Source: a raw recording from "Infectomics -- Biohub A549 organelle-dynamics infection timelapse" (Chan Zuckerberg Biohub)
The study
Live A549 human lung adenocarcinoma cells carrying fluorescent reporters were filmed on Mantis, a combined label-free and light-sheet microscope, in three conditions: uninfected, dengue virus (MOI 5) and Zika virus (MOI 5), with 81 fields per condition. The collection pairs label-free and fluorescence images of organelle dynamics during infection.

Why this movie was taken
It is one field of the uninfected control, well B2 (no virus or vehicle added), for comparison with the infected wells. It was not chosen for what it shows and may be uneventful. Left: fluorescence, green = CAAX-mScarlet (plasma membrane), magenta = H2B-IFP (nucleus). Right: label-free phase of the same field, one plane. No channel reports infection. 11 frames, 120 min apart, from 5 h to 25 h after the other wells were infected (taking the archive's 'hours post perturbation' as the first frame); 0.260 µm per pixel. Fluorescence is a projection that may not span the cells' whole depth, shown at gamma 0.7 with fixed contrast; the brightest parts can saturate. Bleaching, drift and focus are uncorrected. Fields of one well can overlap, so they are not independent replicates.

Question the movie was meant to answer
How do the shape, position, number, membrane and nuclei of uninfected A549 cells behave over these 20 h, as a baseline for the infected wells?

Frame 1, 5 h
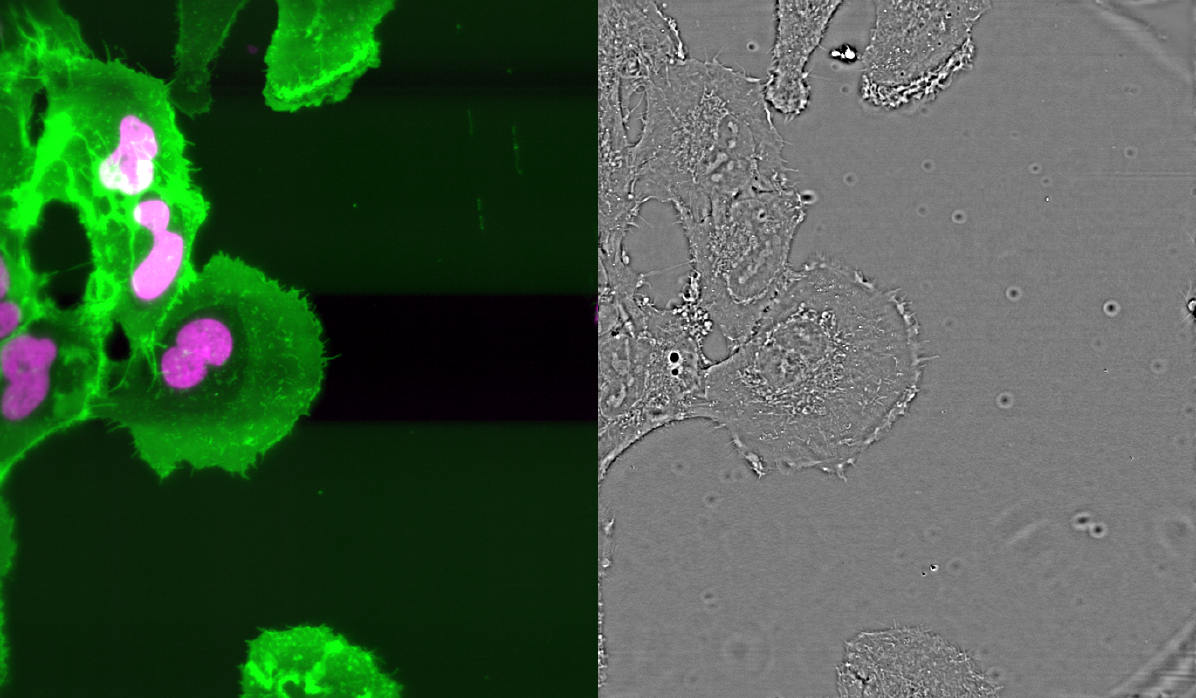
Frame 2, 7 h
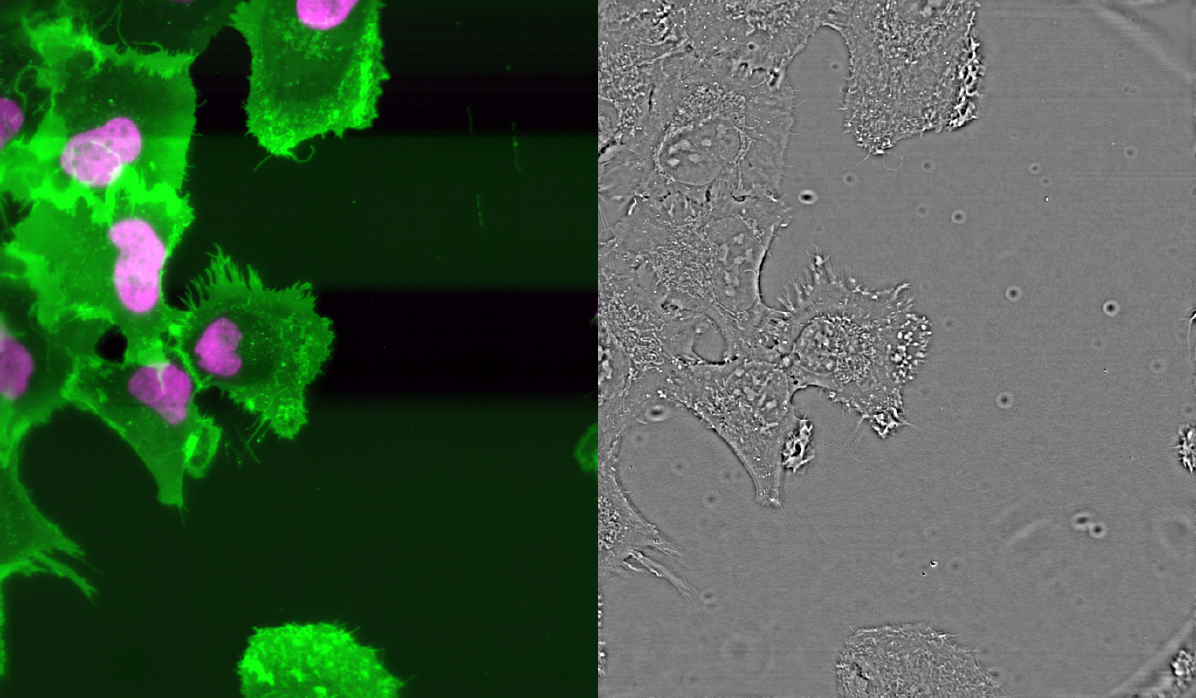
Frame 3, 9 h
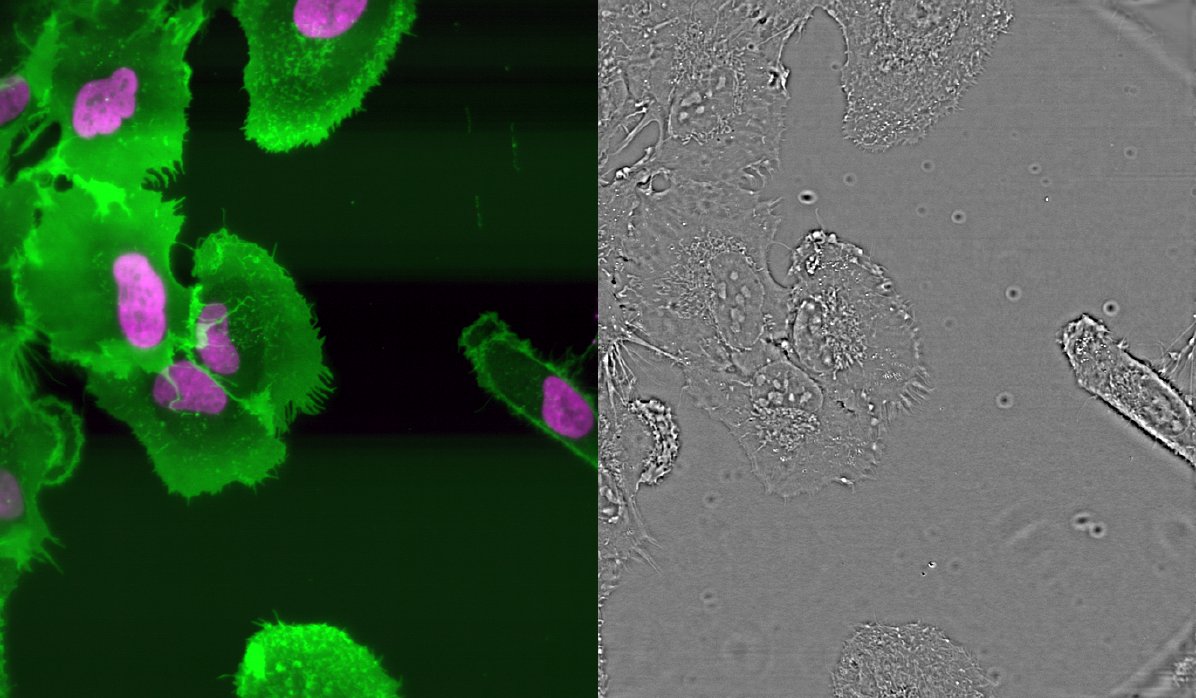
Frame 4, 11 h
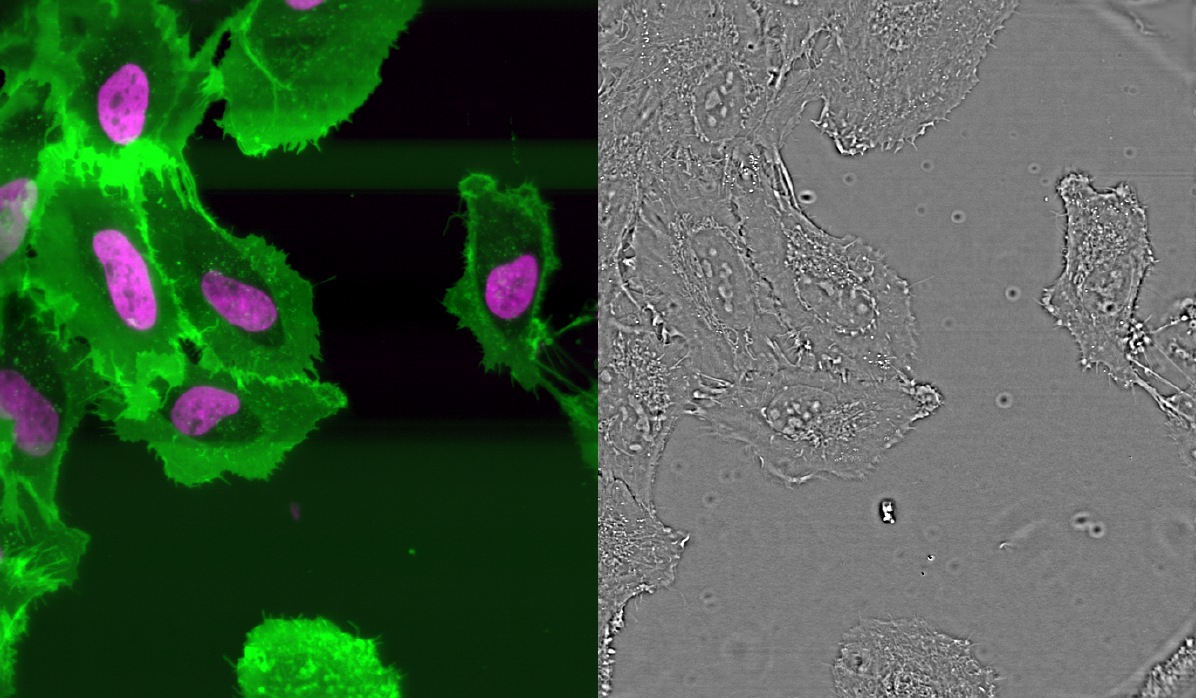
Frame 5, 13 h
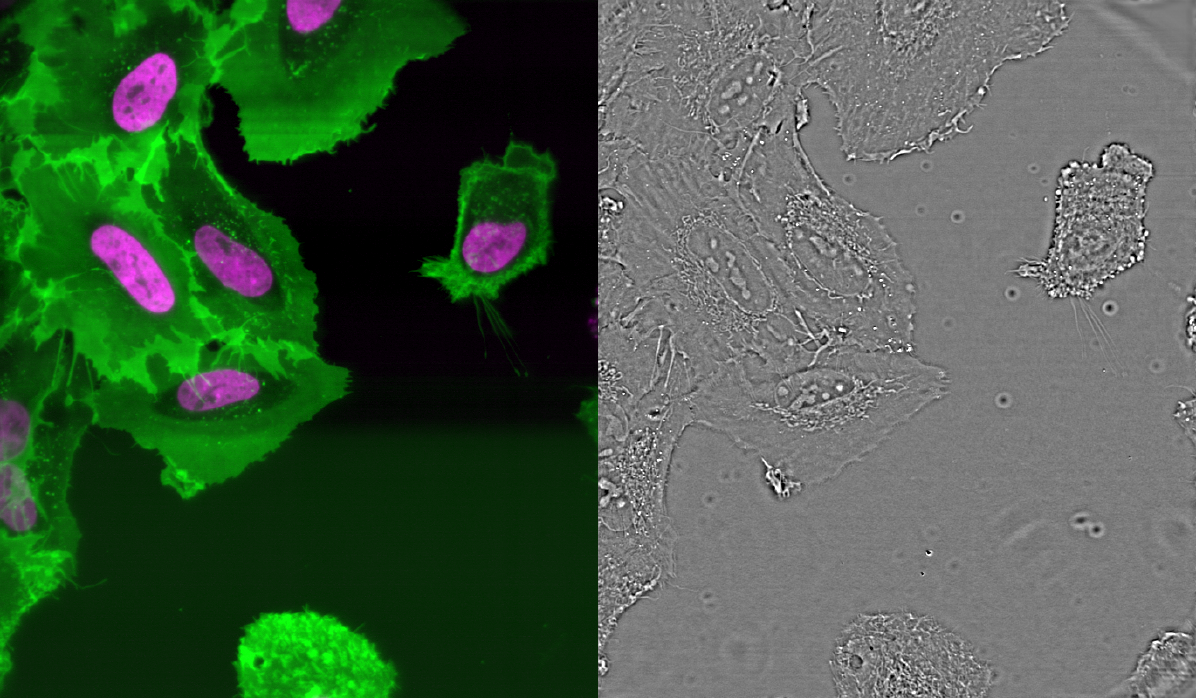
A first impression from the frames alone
A nuclear pinch disappears and returns, possibly at the same place along the nucleus. Seen: at 5 h this nucleus is a dumbbell with a smaller upper lobe and a larger lower lobe. It is a bean at 7 h, a smooth oval from about 11 to 21 h, curved at 23 h and a dumbbell again at 25 h. Its long axis can be followed as the upper end swings toward the island's inner side, and the smaller lobe at 25 h lies at that same end. Inference: the waist may return to a fixed site, such as a weak patch of lamina, a permanent fold, or the side facing the microtubule-organising centre, instead of forming wherever force happens to act. The notes treat the lobulation as reversible but do not ask whether its position is remembered.

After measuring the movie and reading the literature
One nucleus pinched twice in the same region
In one uninfected lung cancer cell, the nucleus was pinched at 5 h, almost smooth for most of the day and pinched again by 25 h, both times about a third of the way along from the same end, but whether this is the exact same spot could not be shown.

Three tests that a remembered pinch site would need are missing or went against it. The pinch at 5 h could not be tied to a nuclear landmark, because that frame is 81% saturated. From 7 to 25 h, the place of the dent relative to an edge nucleolus shifts by about 2-5 µm, from one side of it to the other. And no chance level for recurrence, 3D view or lamina label was available.

What is seen is narrower and solid. One uninfected A549 nucleus (1 nucleus, 11 of 11 frames) was a dumbbell at 5 h, had no waist from 7 to 21 h and was pinched again at 23-25 h. Both pinches fell about a third of the way along: 0.34, then 0.33 and 0.38 of the length. Nucleoli, dark in H2B and bright in phase, show that the ends did not swap from 7 to 25 h. The side bearing the edge nucleolus was dented in all 11 frames and at four thresholds. In the smooth frames this dent is only about 1.5-4 pixels deep, similar dents occur elsewhere, and at 15 h the opposite side is dented more.

The pattern does not generalise. Of three nuclei examined with landmarks, this one returned to the same region, one was ambiguous and also notched near its end, and a neighbour notched elsewhere later. No clean repeat was seen in five other movies. A match this close has roughly a one-in-six chance of being accidental, by a rough estimate.

The cause is untested. Dents tend to face organelle-rich phase texture, in 110 of 170 nucleus-frames and 41 of 56 for deep dents. The trend is modest, nearly absent in one movie (16 of 31), and built from repeated frames of the same cells. In the target it could account for the side of the dent, not its position along the nucleus. I favour ordinary history-dependent shaping.

The images could mislead in three ways. Projection can turn tilt or twist into a waist. Saturation hides the landmarks at 5 h. Blur beside an edge nucleolus could produce or exaggerate the shallow dents, though not the 3-5 µm pinches. Two-hour sampling could also hide other pinches.

The record has no paper. The nearest paper opened, PMC13650492, reports reversible nuclear wrinkles with crowding and spreading; PMC13761373 reports blebs as persistent rupture sites. What remains new is a single nucleus pinched twice in the same third, a lead for lamin and centrosome imaging in 3D at short intervals.

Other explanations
- Lasting weak patch or fold in the lamina at one site (about 15%). For: dent on the same side in 11/11 frames; a nucleus in field_B_2_005000 kept a waist at one place while it relaxed slowly from 7 to about 23 h. Against: the 2-5 µm change of offset from the edge nucleolus; similar shallow dents elsewhere; the neighbour's later notch at another place (s=0.60 at 23 h after 0.35-0.46 at 9-13 h); no lamin label.
- Pure coincidence in a nucleus picked for being striking (about 20%, overlapping the leading explanation, which also needs no memory). If waists can fall anywhere at s=0.2-0.8, agreement within about ±0.05 occurs about 1 time in 6 (rough estimate; no null distribution was measured).
- Waists fall in gaps between nucleoli. The field_B_2_003001 nucleus pinched apparently in one gap at 11, 21 and 25 h, but its ends are ambiguous from 11 to 13 h and at 13 h it was notched near an end (s=0.82-0.87). Untested.
- Edge nucleolus fakes the residual dent. Dents remain at 30-45% thresholds, below nucleolar intensity (0.56-0.70 of median), but blur could move the contour 1-2 px. Not excluded for the shallow dents; cannot explain the 3-5 µm pinches.
- Tilt or twisting seen in projection: cannot be excluded without the 3D stack. Two separate nuclei: unlikely, since H2B is continuous at 25 h and nucleolar order is kept.

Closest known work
Nearest: PMC13650492 (opened by keyword). Live MCF10A lamina wrinkles come with crowding, go with separation or spreading, and persist at high density. Same: reversible folding. Differs: lamin wrinkles, not a whole-nucleus waist; no return to one site in the passages read.
Others, all opened by keyword:
- PMC13761373: nuclear blebs are plastic and are persistent sites of repeated rupture. Closest idea of reusing one site; herniations, not dents.
- PMC8730821 and PMC10308086: viscous, cumulative shaping of a nucleus with excess lamina. No return to a site in the passages read.
- PMC11647624: vimentin at nuclear concavities, A549 also tested. No site tracking in the passages read.
- PMC9376816: local invaginations around microposts; externally imposed.
What is left as new: one nucleus pinched twice in the same third, without proof of one site.

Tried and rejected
- End swap from 7 to 25 h: rejected by nucleolar order. Between 5 and 7 h it is only unlikely.
- Dark edge patch as an open fold: rejected, it is phase-bright like other nucleoli.
- Threshold as the cause of the dent: four levels tested, dent kept, close to the resolution limit.
- Drift: 1 px or less per step.
- Exact return registered to the edge nucleolus: not upheld; the offset changes by 2-5 µm.
- Site memory as a general rule: not supported.
- Recurrence rate from automatic tracks: not computed, because several tracks switch cells or merge neighbours; some merged objects may also be in a check.
- Not run: measured null for dent recurrence, per-cell texture test, crowding measurement, Zika fields. Not possible here: 3D, lamin or centrosome tests.

